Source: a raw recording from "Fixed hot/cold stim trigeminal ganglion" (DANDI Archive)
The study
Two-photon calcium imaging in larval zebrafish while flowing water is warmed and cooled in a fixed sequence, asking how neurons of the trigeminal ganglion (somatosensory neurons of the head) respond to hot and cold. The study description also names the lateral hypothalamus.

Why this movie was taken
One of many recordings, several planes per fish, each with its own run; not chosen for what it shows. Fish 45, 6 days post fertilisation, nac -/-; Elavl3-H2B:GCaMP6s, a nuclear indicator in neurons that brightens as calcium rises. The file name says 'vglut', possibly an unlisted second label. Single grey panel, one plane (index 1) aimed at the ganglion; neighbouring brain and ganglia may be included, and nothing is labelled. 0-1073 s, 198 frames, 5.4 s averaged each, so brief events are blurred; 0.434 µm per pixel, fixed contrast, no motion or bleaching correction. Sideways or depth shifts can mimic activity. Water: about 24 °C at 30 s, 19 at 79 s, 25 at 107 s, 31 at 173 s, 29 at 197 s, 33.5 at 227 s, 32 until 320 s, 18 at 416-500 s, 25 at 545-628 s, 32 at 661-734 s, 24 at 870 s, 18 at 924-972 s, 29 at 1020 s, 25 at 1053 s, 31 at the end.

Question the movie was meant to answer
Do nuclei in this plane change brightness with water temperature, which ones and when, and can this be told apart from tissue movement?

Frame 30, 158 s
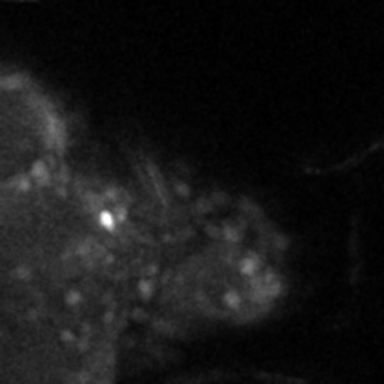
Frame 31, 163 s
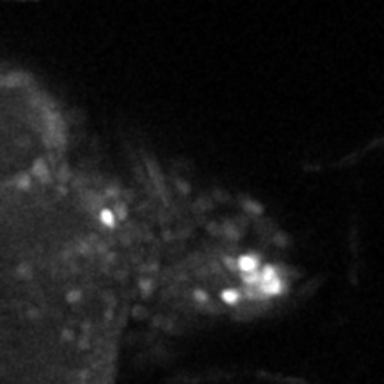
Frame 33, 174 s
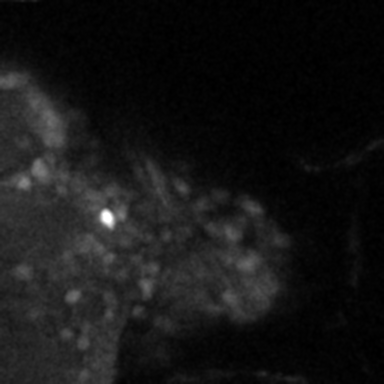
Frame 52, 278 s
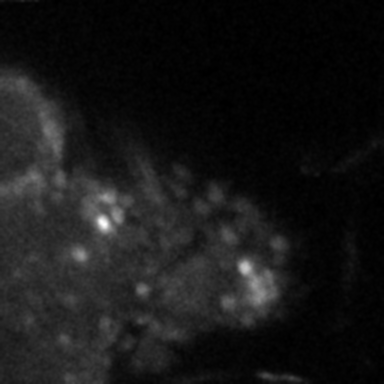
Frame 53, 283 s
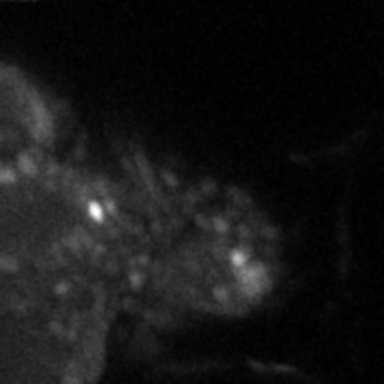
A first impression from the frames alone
Many lobe-tip neurons fire as one intermittent unit, only in warm water. In the frames, several nuclei light up together within one 5.4 s frame and fade within one or two frames, repeatedly at about 28-33 °C and never at 18-25 °C. This happens even at steady 32 °C (for example 278 s, 670 s and 735 s). Established knowledge: primary sensory neurons do not normally excite one another through synapses, so separate heat-gated endings should give staggered or sustained responses, not shared brief bursts. Inference: a common event probably drives them. It could be small struggles or self-generated flow that become likelier in warmth, efferent input, or coupling between the cells. The lobe might also be a mechanosensory or lateral-line ganglion that reports heat-driven movement, not a heat-sensing one.

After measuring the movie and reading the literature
Head sensory neurons fire together when the head jerks
In four of five larval zebrafish (three clearly, one weakly), a group of neurons in a head sensory ganglion lit up together for a few seconds, mostly but not only in warm water, and in the three clear fish nearly every burst came with a tiny jerk of the tissue; whether the movement causes the firing is untested.

Cause and cell type cannot be tested here: no behaviour video, paralysis, flow-alone run, markers or fast frames exist. What can be counted is when a group of ganglion neurons fires and whether the fish moves.

In the main movie a cluster at the lobe tip bursts 12 times, with burst frames in 0 of 106 frames at 17-26 °C and 21 of 63 above 28 °C. After the 283 s jump, all seven measured nuclei took part in 7 of 8 bursts and none fired outside one; at 310 s and in some earlier bursts only part of the group responded, so recruitment is graded. Correlations survive local background subtraction (r = 0.71-0.96). Each burst is nearly gone two frames later, while cold-active neighbours usually stay lit. Synchrony is shown only to the 5.4 s frame.

Similar bursts appear in four of five other movies: clearly in a second plane of the same fish and in fish 48 and 60, weakly in fish 53; fish 98 is uninformative. Fish 45 burst only in warmth (23 of 23), but 10 of 36 bursts in the other three fish came below 26 °C, two below 22 °C. Warmth biases the bursts and is not required; even the bias is not significant in fish 60 and 53.

The first reader proposed movement as the common event. I tested it on a brain region that excludes the ganglion, against frames matched for temperature and its slope. Jerk was two- to three-fold higher at bursts in all four clear movies (p at most 0.0004), and 45 of 46 bursts exceeded their matched median, including 5 of 6 cool-water ones. The jerk is mostly under one pixel (0.43 µm), far too small to produce several-fold brightening of nuclei confined to the ganglion. So the bursts are real activity that accompanies movement.

Several results limit this. Fish 53 failed the test (1 of 3 bursts). Sixteen of the 50 highest-jerk frames had no burst nearby. A cruder motion measure agreed in one of four movies. The largest displacement, 283-294 s, followed a burst already visible at 278 s. Order is therefore open: movement may excite touch-sensitive cells (my preferred reading, 0.55), heat-excited cells may provoke movement (0.2), or flow transients may move fish and skin together (0.15; onsets align across some movies within one frame, never significantly at exact frames).

No source paper was found. The nearest paper opened, PMC10423815, reports spontaneous peaks of unknown origin in larval trigeminal neurons. What remains as new is their group timing, warm bias and coincidence with jerks. That is a modest result, since self-movement exciting touch afferents would be ordinary; unaveraged frames with tail video, with and without paralysis, would settle it.

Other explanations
1. Heat or noxious input fires these cells first and the movement is the response (0.2). For: fish 45 bursts only in warmth (23 of 23 bursts in 2 movies); the 278 s burst precedes the large displacement. Against: 10 of 36 bursts in fish 48, 53 and 60 came below 26 °C; no sustained firing at steady 32 °C. 5.4 s frames cannot order firing and movement.
2. Apparatus or flow transients that move the fish and touch the skin (0.15). For: they would also give jerk; onsets match within one frame for main vs fish 48 (6 of 12, p = 0.012), main vs second plane (7 of 12, p = 0.038), second plane vs fish 60 (p = 0.031) and fish 48 vs 60 (p = 0.033), uncorrected. Against: 0 of 10 pairs significant at exact frames; main vs fish 60 p = 0.78.
3. Coupling between cells, intrinsic pacemaking or efferent drive (0.1). For: fixed membership, repeats at 11-54 s in warmth. Against: bursts track movement in 45 of 46 cases in clear movies; graded recruitment. Not isolated by any test here; efferent drive accompanying movement is not excluded.
4. Motion or depth artefact (<0.03). The new jerk result makes this the rival to check: the jerk is under 1 px in nearly all bursts (2.2 px once) while brightening is up to several-fold, nucleus-shaped and confined to the ganglion. 
5. Lateral-line instead of trigeminal identity: unresolved. PMC10423815 finds strong spontaneous peaks in trigeminal, not anterior lateral-line cells, which leans trigeminal.

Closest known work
Nearest opened: PMC10423815 (passages). Larval zebrafish trigeminal neurons show strong spontaneous calcium peaks in most recordings, unlike anterior lateral-line cells; the source is called unclear, with intrinsic or efferent drive proposed; some trigeminal cells prefer fast touch. Same: spontaneous peaks, probably the same ganglion. Left as new: group synchrony, warm bias and coincidence with small tissue jerks, none of which appear in the passages read.
PMC12140901 (opened, passages): simultaneous firing of adjacent mouse DRG neurons after nerve injury, linked to vessel movement and Piezo2. Same: neighbouring afferents firing as a group, mechanically triggered. Differs: mouse, injury, no temperature. It cites Zheng et al. 2022 (PMC8776619, could not be opened).
PMC4179717 (opened, passages): gating of touch interneurons during self-movement in zebrafish embryos; background only.
Haesemeyer et al. 2018 (PMC5985529, could not be opened): heat-evoked swimming; known by title and from memory, a lead only.

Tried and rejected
Scattered light from one bright cell: rejected by annulus subtraction. All-or-none firing: rejected, recruitment is graded. Warmth as a requirement: rejected across fish; warm bias by circular shift was p = 0.005, 0.01 and 0.045 in the main movie, second plane and fish 48, but only 0.056 in fish 60 and 0.20 in fish 53. Registration jerk from the whole image: replaced by the brain-crop test, because brightening of the ganglion could bias it; fish 53 passed the former (p below 0.0002) and failed the latter, so its pass is not used. Three main-movie burst frames near the jump or end, and others without matched controls, could not be tested (8 of 12, 9 of 11, 7 of 9, 22 of 24, 3 of 3 bursts were tested). Fish 98: a 14-member group came out of the screen, but its trace is slow and the whole field changes with it. Brain nuclei locked to bursts: none convincing. A check failed (software) and gave no result. 

Processing: the 13-frame averaging cannot create the bursts, since several-fold nuclear brightening needs real signal, but it makes events within 5.4 s look simultaneous, so synchrony is shown only to that limit. Fixed contrast clips bright pixels; gamma was undone. Excerpting (one plane, five other movies) was not random to me: counts refer only to these. Cells in other movies were chosen by their synchrony, so their r values are optimistic.

